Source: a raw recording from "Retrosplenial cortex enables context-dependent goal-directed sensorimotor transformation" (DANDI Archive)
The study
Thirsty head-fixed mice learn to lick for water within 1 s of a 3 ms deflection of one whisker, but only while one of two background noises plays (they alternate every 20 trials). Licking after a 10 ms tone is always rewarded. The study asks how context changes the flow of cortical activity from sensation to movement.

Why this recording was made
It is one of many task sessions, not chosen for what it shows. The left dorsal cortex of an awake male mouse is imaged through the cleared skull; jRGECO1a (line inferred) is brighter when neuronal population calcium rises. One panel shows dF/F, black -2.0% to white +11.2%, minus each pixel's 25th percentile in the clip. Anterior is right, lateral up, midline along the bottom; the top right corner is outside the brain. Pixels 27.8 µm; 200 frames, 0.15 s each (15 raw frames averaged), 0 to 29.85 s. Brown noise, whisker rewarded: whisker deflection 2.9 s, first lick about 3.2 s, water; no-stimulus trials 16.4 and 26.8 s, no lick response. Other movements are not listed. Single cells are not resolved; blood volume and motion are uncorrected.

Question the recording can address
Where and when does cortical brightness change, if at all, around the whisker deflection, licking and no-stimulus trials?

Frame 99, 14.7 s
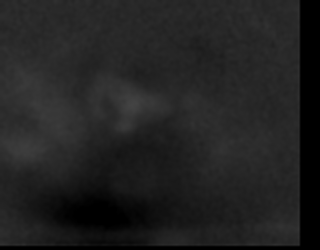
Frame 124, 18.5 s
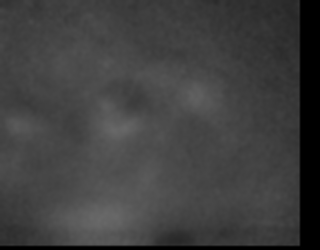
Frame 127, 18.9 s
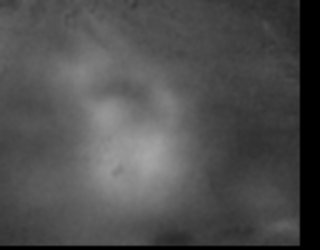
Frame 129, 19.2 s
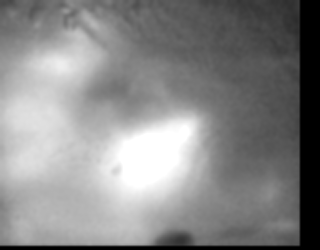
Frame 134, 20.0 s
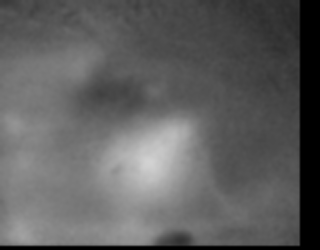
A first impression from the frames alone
One posterior domain switches off and on within nearly the same border. Seen: at 14.4 and 17.0 s the low is almost the same shape, with a rounded anterior edge and a straight oblique medial edge, 2.5 s apart. At 23.9 s a burst of about 4% fills roughly the same domain and stops near the same anterior edge. Flips occur both ways: bright at 16.2 s then at the display floor by 16.7 s, low at 23.1 s then bright by 23.7 s. Established: local up and down states occur in quiet wakefulness. Inference: a cortical area or retinotopic sector may switch as a unit, with its border limiting spread of both silence and activity. Blood volume is a poor fit for the quick reversals but is not excluded. The repeated border is not explained by the notes.

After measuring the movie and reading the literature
Visual-area-shaped brightness swings in mouse cortex
In one recording a patch at the back of the mouse's cortex, about where primary visual cortex lies, repeatedly dims and brightens within nearly the same outline, as expected when one cortical area's ongoing activity rises and falls together.

What cannot be settled comes first: there is no retinotopic map, haemodynamic correction, unit recording or eye tracking here, so the area's identity and the cause of the changes are inferred.

What is seen is clear. A patch at the back of this mouse's cortex goes dark at 14.1-14.55 and 16.5-17.25 s with the same rounded front edge and oblique medial edge, and fills with light at 23.55-24.15 s, stopping near the same front edge. Eight of eight hand-chosen transitions overlap that outline (Jaccard 0.57-0.81). Choosing nothing by hand, 19 of 45 large steps were local; 7 of 8 falls matched the outline built only from rises. Because each blob had to cover the same core, I used a null with the same constraint: 8 of 8 falls exceeded their null median, 4 of 8 the 95th percentile.

The border leaks. A broad low at 9.6 s ignores it, frame 112 spills out, the 23.1 s low fills only a band, and the later burst spreads medially. Brightness is graded rather than two-level, so 'switches off and on' is too strong.

The repeat is real but uneven. Posterior lows and highs can be seen in four of four other calcium movies. The constrained test supports a shared outline in three of them (same mouse again, PB188, PB190) and not in PB178, where 10 of 22 falls exceed the null median. The one tdTomato movie gave no localised step.

Processing could have helped the look: the display floor sharpens the black edge, per-pixel percentile subtraction adds a fixed map, and 15-frame averaging hides fast spread. Differences between frames cancel the fixed map, and rises, which are not clipped at the floor, give the same mean outline as falls (0.86), so processing is unlikely to have made it. Blood volume is unlikely as the main cause: local changes of 1.6-2.7% occur in one frame and a vessel crosses the patch without following its edge.

The simplest reading is ongoing activity that is coherent across primary visual cortex, perhaps with neighbouring visual areas, and partly independent of the rest. The core lies about 1.7 mm behind whisker cortex.

The source paper's passages on averaged task responses and pre-stimulus correlations do not describe it. The general result is known: spontaneous widefield activity divides mouse cortex into reproducible domains with borders like the areal map (PMC10174627), and ongoing fluctuations in awake task mice differ by area (PMC6510533). What remains is an illustration, from one movie with partial repeats, that individual lows and highs share an outline.

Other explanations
1. Local two-state up/down switching: about 15% as a literal account. For: abrupt local changes. Against: graded levels; 0.15 s averaging and population signal cannot show cellular states. 2. Blood volume as main cause: about 4%. For: no correction, one control movie only. Against: local changes of 1.6-2.7% in one frame (91->92, 98->99, 110->111), no vessel shape, no localised step in tdTomato. 3. Processing artefact: about 2%. The -2% floor clips over half the core in 8 frames (65, 66, 95, 96, 112, 114-116) and sharpens the black edge, and subtracting the 25th percentile adds a fixed map; but differences cancel that map and unclipped rises have the same mean outline (J 0.86). 4. Light, eye or pupil change, or arousal, as trigger of some events: about 25%, untestable; compatible with the main reading. 5. A retinotopic sector or V1 plus higher visual areas rather than V1: about 25%. 6. Outline imposed by my seed and window: partly true for the overlap values, as a check shows; does not account for the main movie but could account for PB178.

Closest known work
Nearest, opened: PMC10174627: ICA of about 20 min of spontaneous GCaMP activity gives reproducible functional domains, with regional borders resembling the reference map, V1 and higher visual regions included. Same: ongoing widefield signals reveal areal borders in single mice. Differs: statistical components, many domains per hemisphere; no event-by-event match of lows and highs was seen in the passages read. PMC6510533 (opened): ongoing fluctuations in awake task mice differ by area, monocular V1 being less bilateral; does not compare outlines of single events in the passages read. PMC5550430 (opened): drug-induced interictal events in V1 are standing waves with a fixed map; differs in being epileptic. PMC7179949 (LocaNMF) and PMC5444901 (up/down transitions): abstracts only. Left as new: only the event-level illustration that lows and highs share an outline.

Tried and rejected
Local decorrelation outside the chosen events did not single out the outline (53% of shifted positions as high; 62-91% in the other movies). Gradient along the border against shifts: five transitions strong (98->100, 116->122, 82->83, 153->155, 155->160: 0-0.2% of shifts as high), four at 4-7% (90->92, 94->95, 165->169, 195->196), three weak (109->112 22%, 185->187 31%, 64->65 88%). Unselected steepest points: 60-65% within 10 px of the median in the main movie, 38-61% in the other calcium movies, against about 32% if uniform; template lines were not registered to other mice. Falls with J>0.5 to the movie's own rise outline: 7/8 main, 8/13, 3/6, 5/22 and 6/8 (29/57 overall); rises to the fall outline 7/11, 4/8, 4/5, 9/17 and 2/7 (26/48). The freely shifted null was too lenient and was replaced by a seed-conditioned one. A 94% single mode inside the domain is inflated by global changes and not relied on. The first floor count was swamped by the frame margin.

